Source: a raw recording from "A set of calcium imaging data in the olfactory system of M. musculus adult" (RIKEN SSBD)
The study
In vivo two-photon GCaMP imaging of the adult mouse olfactory system, from sensory neurons to mitral/tufted cells, comparing activity during nasal airflow and during odors at several dilutions.

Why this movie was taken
It is one trial of a concentration series (blank, 1:8100, 1:2700, 1:900, 1:300), made to compare dilutions. A living, tracheotomized mouse receives artificial sniffing, one cycle per 0.6 s (inferred). Odor 'Pna' (probably phenethylamine) at 1:2700 is read from the file label. GCaMP3 (brighter when calcium rises) is in mitral/tufted cells; that these are dendrites in glomeruli is inferred, and no structure is labelled. Both panels show the same 509 x 24 µm strip. Top: gray fluorescence, fixed contrast, lightly smoothed. Bottom: dF/F against the 48-53 s mean, 4 µm blur: black no change, red +30%, yellow +80%, white +150% or more, blue -25%, cyan -50%. 207 frames, 0.106 s apart, each the mean of 3 scans, cover 48.0-69.8 s of a 73 s recording. Stimulus times are not recorded; onset near 55 s is inferred from sampled trials of the series. No sniff trace; no motion, bleaching or detector-offset correction.

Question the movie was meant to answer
Does fluorescence in the strip change around the presumed odor time at this dilution, and if so where, when and in which direction?

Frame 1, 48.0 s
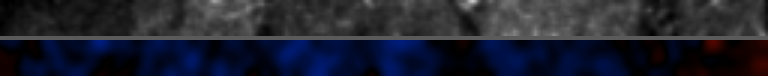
Mitral and tufted cells are the output neurons of the olfactory bulb, and this strip probably crosses their dendritic tufts in several glomeruli. Brighter, finely textured patches about 100 µm across, roughly glomerular size, alternate with darker gaps that may be vessels or periglomerular cell bodies. In each glomerulus, sensory axons expressing one odorant receptor release glutamate onto the tufts, while local interneurons shape and limit the excitation. Calcium then enters the dendrites through glutamate receptors and voltage-gated channels, and GCaMP3 brightens, lagging the spikes. Sensory neurons can also respond to airflow itself, so the artificial sniffs may drive a 0.6 s rhythm without odor.

The trial asks whether Pna at 1:2700 excites or suppresses particular glomeruli. If it is phenethylamine, other work shows that trace amine-associated receptors, notably TAAR4, detect it with high sensitivity, but nothing identifies their glomeruli here.

The circuit is now in its presumed pre-odor state. GCaMP3 sits slightly below its own 48–53 s mean across most patches, with small positive spots near one end, including the enlarged one. This broad, shallow dip could be a low point in sniff-driven or spontaneous activity, though noise or slight tissue motion could produce it too; one frame cannot separate them.

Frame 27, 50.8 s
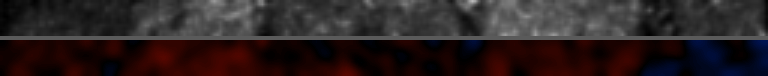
Before the presumed odor, calcium in the mitral/tufted dendrites rises and falls together across several glomeruli about every 0.6 s. GCaMP3 peaks near 48.3, 49.0, 49.5 and 50.1 s and again now, swinging about 6% either side of baseline in the brightest patches and 3–4% in the middle and dim ones. This regular, shared cycle makes random noise a poor explanation for the first dip, which was one of its troughs.

The period matches the artificial sniffs, so airflow-driven sensory input is the likely source. In other work, sensory neurons carry mechanical as well as odor signals to the bulb [PMC12506969]. Sideways tissue movement is under 0.1 µm per cycle, too small to explain the swings, but movement through the focal plane remains possible.

The patch beyond the dark gap near one end follows only weakly, by about 1%, and tends to peak earlier in the cycle, so it is slightly down now while the others are up. Its dendrites may be excited at a different sniff phase, or inhibited by interneurons while the others are active. An odor response must exceed these swings or outlast them.

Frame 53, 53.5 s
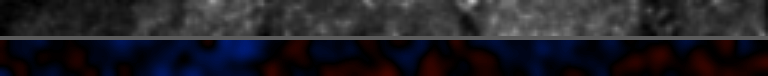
The mitral/tufted dendrites are still in their pre-odor rhythm, with no sustained response in any glomerulus. After 50.8 s, GCaMP3 peaks near 51.3, 51.9, 52.5 and 53.1 s, with troughs at 51.0, 51.6, 52.2, 52.8 and about 53.4 s; the drop is clearest in the bright patch before the first dark gap. The swings stay at about 6% or less in cycle amplitude.

The steady 0.6 s spacing strengthens the case that each artificial sniff drives glutamate release onto the tufts. Movement of the tissue through the focal plane remains possible, although it would have to affect whole patches almost uniformly and shift their timing differently.

The end patch rises by about 6–7% at 51.7 and 52.8–53.0 s, during or just after the troughs of the others, and is back near baseline at their 53.1 s peak. It therefore peaks roughly 0.2 s before them, which fits a shifted sniff phase better than strict opposition. Such phase differences between glomeruli are expected if airflow reaches their sensory neurons, or is shaped by local inhibition, at different times.

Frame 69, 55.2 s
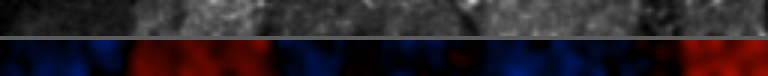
Two glomeruli are probably starting to respond to the odor, because their mitral/tufted dendrites now hold calcium above baseline while the rest of the strip falls. The bright patch before the first dark gap, with its dimmer neighbouring part, rose with the others at 54.9 s but skipped their drop, reaching about +10% at 55.2 s. The end patch went from slightly below baseline to about +14% within about 0.3 s, twice its largest earlier rise. Odor-driven glutamate release onto these tufts would explain both, and the timing fits the presumed onset near 55 s. The end patch often rises at this phase, as at 54.0 s, so only its size is new; one frame cannot show persistence.

Highs near 53.7, 54.3 and 54.9 s continue the 0.6 s sniff rhythm up to this point. Such quick falls are demanding for GCaMP3, so sniff-locked movement through the focal plane may contribute.

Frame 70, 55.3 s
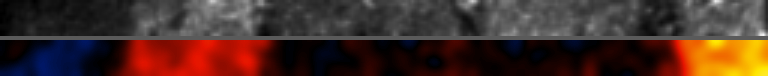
The odor is now very probably driving two glomeruli. Calcium in the end patch's mitral/tufted dendrites jumps within about 0.1 s from about +15% to roughly +60%, well beyond any earlier swing. The bright patch before the first dark gap climbs more gently, to about +25%. The middle patches only return to around baseline, so tissue motion alone is now a poor explanation.

Each rise fills its patch and stops near its border, as expected if sensory axons carrying one receptor release glutamate onto a shared tuft. In other work, external tufted cells and gap junctions between sister mitral cells help recruit a whole glomerulus together; that may explain the steep, patch-wide rise here. The end glomerulus may receive more sensitive input or simply respond earlier in the sniff.

The dim region at the opposite end remains slightly below baseline, within its earlier swings, so inhibition there is not established.

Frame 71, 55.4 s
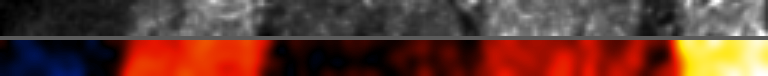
A third glomerulus now appears to be joining the response, about 0.1–0.2 s behind the first two. Mitral/tufted dendrites in the bright patch just before the end patch go from near baseline to roughly +15–30%, brightening across most of the patch. A sniff-cycle peak is due about now and this size overlaps earlier swings, so one frame does not prove an odor response. However, the adjoining middle patch stays near baseline, which argues against a shared rise.

Meanwhile the end glomerulus keeps accelerating, to about +80–120%, while the patch before the first dark gap creeps to about +35–40%. In other work, glomeruli whose receptors bind an odor more tightly are recruited earlier and more strongly within a sniff; that ranking probably applies here, although GCaMP3's nonlinear response to calcium exaggerates the differences.

The dim opposite end remains slightly below baseline but is no deeper, so inhibition is still unproven.

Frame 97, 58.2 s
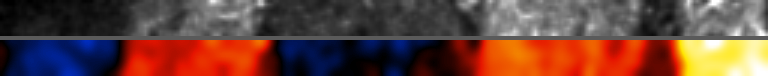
All three glomeruli are responding to the odor, because calcium in their mitral/tufted dendrites stays raised for nearly 3 s, across several sniffs. This confirms the third one, just before the end patch.

The responses build over the first two sniffs, not gradually. The end glomerulus reaches about +140% on the first and +150% or more on the second. The first-gap glomerulus goes from about +45% to +60–65%, and the third from about +44% to +76%, already overtaking it by 56.0 s. Residual calcium adding to renewed input could explain that second step. The first-gap glomerulus then fades faster, while the third keeps sniff peaks near +70% with deep troughs between them. The low at 58.2 s in all three is one such trough on a slow decline, which receptor adaptation or GABAergic inhibition of the sensory terminals could cause.

The middle patches stay within a few percent of baseline on average, so excitation remains selective. The dim opposite end now averages about 7% below baseline and its sniff swings shrink to about a third. It behaves the same way at the other three dilutions but not in the blank trial, so odor-linked suppression, perhaps by interneurons, is plausible.

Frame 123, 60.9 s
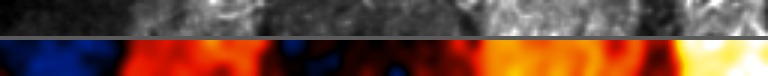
The three responding glomeruli are holding their odor response, with the sniff rhythm riding on a slow decline. Calcium in their mitral/tufted dendrites peaks every 0.6 s, near 58.5, 59.1, 59.7, 60.3 and 60.9 s. From the first to the last of these peaks the end glomerulus falls from about +140% to +126%, the third from about +60% to +54%, and the patch before the first dark gap from about +40% to +30–37%.

Each inhalation probably renews glutamate release before calcium clears, sustaining the plateau. Peaks and troughs both sink, which fits slow adaptation or presynaptic inhibition. The third glomerulus swings by about 12% either side of its mean, twice its pre-odor swing, so the sniffs now modulate it more strongly. The first-gap glomerulus keeps its earlier swing but peaks about 0.06 s earlier in the cycle than before odor, as if odor had advanced its sniff phase. Middle patches swing only about 3% around baseline, so tissue motion cannot supply most of this.

The dim opposite end stays about 8% below baseline throughout with almost no rhythm, making a sustained decrease firmer, though interneuron suppression remains unproven.

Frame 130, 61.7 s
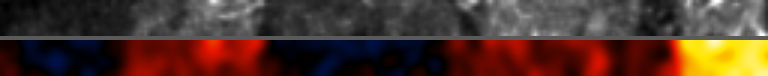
The odor drive is probably ending, because the next sniff-cycle peak no longer restores the response. Calcium in all three responding tufts drops together until 61.1 s. The rhythm then turns up at 61.3–61.4 s, but the third glomerulus gains almost nothing and slides from about +54% at 60.9 s to only +10–15%. The patch before the first dark gap rebounds slightly, to about +30%, then eases to about +20%. The end glomerulus dips to about +80%, recovers to +100% and is now near +85%. Odor leaving the nose is the simplest cause, with weaker receptor drive lost first; adaptation or GABAergic inhibition of the sensory terminals could also contribute. Residual odor or slow calcium clearance may sustain the end glomerulus.

The dim opposite end jumps from about 10% below baseline at 61.1 s to baseline by 61.3 s and now moves with the sniff rhythm again. So abrupt a recovery as excitation wanes argues against steady drift and favors odor-linked suppression, perhaps by interneurons, although nothing here reports inhibition directly. The middle patches oscillate around baseline, with lows at 61.1 and 61.7 s.

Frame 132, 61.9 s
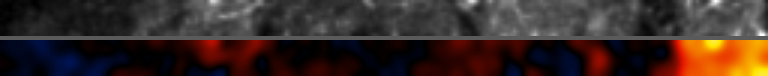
The responding tufts are losing calcium together, probably because odor-driven glutamate release has weakened and pumps and exchangers now clear it faster than it enters. Within about 0.2 s, GCaMP3 in the end glomerulus falls from about +85% to roughly +50–55%. The patch before the first dark gap drops from about +20% to near baseline, and the third glomerulus loses most of its remaining signal. Small spots in all three stay higher, perhaps thicker dendrites that clear calcium more slowly.

The middle patches dip at 61.8 s but return to baseline by 61.9 s while the responders keep falling. This divergence makes shared tissue motion a poor explanation for the whole decline, though a sniff trough may still steepen it.

The dim opposite end is about 3–4% below baseline. That is the size of its ordinary sniff swing and comes at the trough, so it does not undo the recovery from its odor-period decrease.

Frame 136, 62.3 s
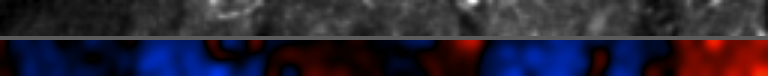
Two of the three odor-excited glomeruli now undershoot, so their mitral/tufted dendrites have probably gone from driven to quieter than at rest. By 62.3 s, GCaMP3 averages about 10% below baseline in the third glomerulus. In the patch before the first dark gap it is about 6% below, and about 13% below in the dimmer neighbouring part. The end glomerulus drops without pause from about +50% to +16%, with a hotter spot remaining; its decay time of about 0.4 s is as expected if calcium entry has simply stopped.

The middle patches rise to about +13% at 62.0–62.1 s, on the sniff schedule, then settle near baseline. Airflow drive therefore seems to continue, but the undershooting patches do not rise with it. That favors odor loss followed by local suppression, perhaps lingering GABAergic inhibition from interneurons or, as other work would allow, afterhyperpolarization and fatigued sensory terminals. The approaching sniff trough may deepen it, and one cycle cannot show persistence.

Small spots inside both undershooting patches remain slightly positive, consistent with slower-clearing dendrites, though slight tissue displacement could also do this.

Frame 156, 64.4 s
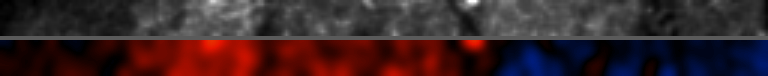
The odor response is over, and each glomerulus is now recovering on its own schedule. In the third glomerulus, mitral/tufted calcium averages roughly 10% below baseline from 62.3 to 64.2 s, about three sniff cycles, and eases at the sniff peaks of 63.9 and 64.4 s. This persistence makes a mere sniff trough a poor explanation. The same undershoot follows odor at the other three dilutions but is absent at this time in the blank, so it is linked to the odor response. The end glomerulus finishes decaying by 63.0 s, then settles about 5% below baseline, so all three responders have now undershot.

The patch before the first dark gap escapes first, climbing sniff by sniff: about +5% at 63.2 s, +12% at 63.9 s and +15–20% at 64.4 s. The middle patches peak at about +12–15% in step with it, a larger sniff swing than before odor, so airflow drive has probably regained this tuft. Lingering local inhibition, fatigued sensory terminals or afterhyperpolarization could explain the undershoots. A small spot beside the gap before the third glomerulus brightens to about +20% just after odor, perhaps a single cell excited at its end.

The dim opposite end is back around baseline.

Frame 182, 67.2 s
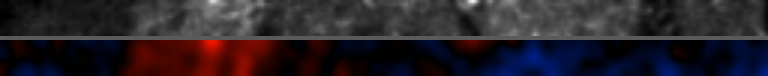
The glomerulus before the first dark gap enters a second, late excitation while the other two odor responders stay quiet. Its mitral/tufted calcium returns almost to baseline in the 64.8 s trough, then reaches about +25–30% on every sniff peak from 65.0 to 66.9 s, falling to +5–15% in the troughs, as now. Averaged over sniffs, it holds near +20%, so the excitation is sustained. Its swing is about 10% either side of the mean, against 6% before odor. The middle patches move with it but peak at only about +15%, and the excess stops at this glomerulus's border, so shared motion or the rhythm alone cannot explain it.

The same late rise follows odor at 1:8100, where it is larger, and at 1:900, where it is smaller; it is nearly absent at 1:300 and in the blank. That makes a spontaneous burst unlikely, and residual odor too, since more should linger at stronger doses. Rebound as inhibition lifts, recruiting a more excitable tuft, is a plausible guess.

The third and end glomeruli average about 4% below baseline, the third still rising and falling with the sniffs. Lingering suppression is possible, but so little could be slow drift. The dim opposite end stays near baseline.

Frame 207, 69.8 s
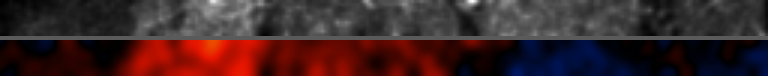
The glomerulus before the first dark gap holds a raised, sniff-modulated state. Its mitral/tufted calcium peaks at about +25–30% on every sniff, as at 68.1 and 68.6 s and again now, and sinks to about +6–15% in the troughs, never fully returning to baseline. Averaged over sniffs it stays near +20%, with no sign of decay to the end. The middle patches swing nearly in step, from baseline to about +10–15%.

Airflow-driven glutamate release probably continues onto a tuft that is now more excitable or less inhibited. Residual odor is less likely, because the end glomerulus, the strongest odor responder, stays just below baseline.

The third glomerulus averages about 4% low, reaching 7–10% only in its troughs. Bleaching uniform across the strip cannot explain this beside a raised neighbour. The blank trial shows an even larger late deficit in the same patch, about 9%, so slow baseline drift, in activity or in focus, is enough to explain it and suppression by the odor need not be invoked this late. The dim opposite end fluctuates around baseline, so its odor-period decrease has not persisted.

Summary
Odorant-receptor axons excite mitral and tufted dendrites glomerulus by glomerulus, while interneurons limit that drive; GCaMP3 reports the resulting dendritic calcium with a lag. From 48 to about 55 s, most of the strip rose and fell together every 0.6 s by about 3–6% around baseline, probably because artificial sniffs drove airflow-sensitive input. The end patch followed weakly and about 0.2 s earlier in the cycle.

At 55.2–55.4 s three presumed glomeruli began responding: the end one fastest, the one before the first dark gap more gently, and the third 0.1–0.2 s later. They built over two sniffs, and the third overtook the first-gap glomerulus by 56.0 s. Sniff swings rode on slowly declining responses until about 61 s, while the middle patches stayed near baseline on average.

Calcium then fell, probably as odor left. The third glomerulus sat about 10% below baseline from 62.3 to 64.2 s, the first-gap one briefly undershot, and the end one settled about 5% low. The first-gap glomerulus then rose again and held near +20%, averaged over sniffs, to the end.

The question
Yes, fluorescence changes around the presumed odor time. Three patches increase from 55.2–55.4 s, remain raised through 60.9 s and largely collapse by 62.3 s. Peaks are +150% or more in the end glomerulus, where the display saturates, +76% in the third and +60–65% in the first-gap one; the middle patches show no large sustained increase during odor. Decreases follow in the responders, and the dim opposite end sits about 7–8% low during odor.

The blank trial from the same strip lacks the large increases: its third patch gains about 5–15%, its first-gap patch first dips and the dim end does not sink. The other three dilutions repeat all three increases and the dim-end decrease. Attribution to the odor is therefore strong, although stimulus times and the odor's identity remain inferred and each dilution was checked in one trial. If the labels give true dilutions, this trial is not a step on a rising curve: the first-gap response is largest at 1:8100 and smallest at 1:300. In other work, nearly half of mitral/tufted glomeruli respond non-monotonically to concentration [PMC11908152, preprint].

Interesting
1. The first-gap glomerulus rose again after its undershoot and stayed raised. This late rise averages roughly +30% at 1:8100, +20% here, +12% at 1:900 and almost nothing at 1:300 or in the blank, the opposite of what residual odor predicts. Rebound excitability, with airflow recruiting a less inhibited tuft, is a guess. Repeats in randomized order, with and without airflow after odor, would test it.

2. The third glomerulus started later, was the more strongly modulated by each sniff of the two weaker responders, fell sooner than the end one and undershot for about three sniff cycles. The undershoot recurs at every dilution but not in the blank. At 1:300 its response fades almost completely before odor ends, so adaptation or inhibition probably grows with dose; imaging sensory axons and tufts together, then blocking GABA-B receptors, would help separate these. Its small late deficit also occurs in the blank and need not be odor-related.

3. The dim opposite end sank during odor, lost most of its sniff rhythm and recovered within about 0.3 s as the odor response ended. It sank at all four dilutions and not in the blank, so I am fairly confident the decrease is odor-linked. Lateral suppression by interneurons is plausible but unproven, and its true size is uncertain because fluorescence is weak and detector offset was not subtracted. Offset correction and interneuron silencing would test it.

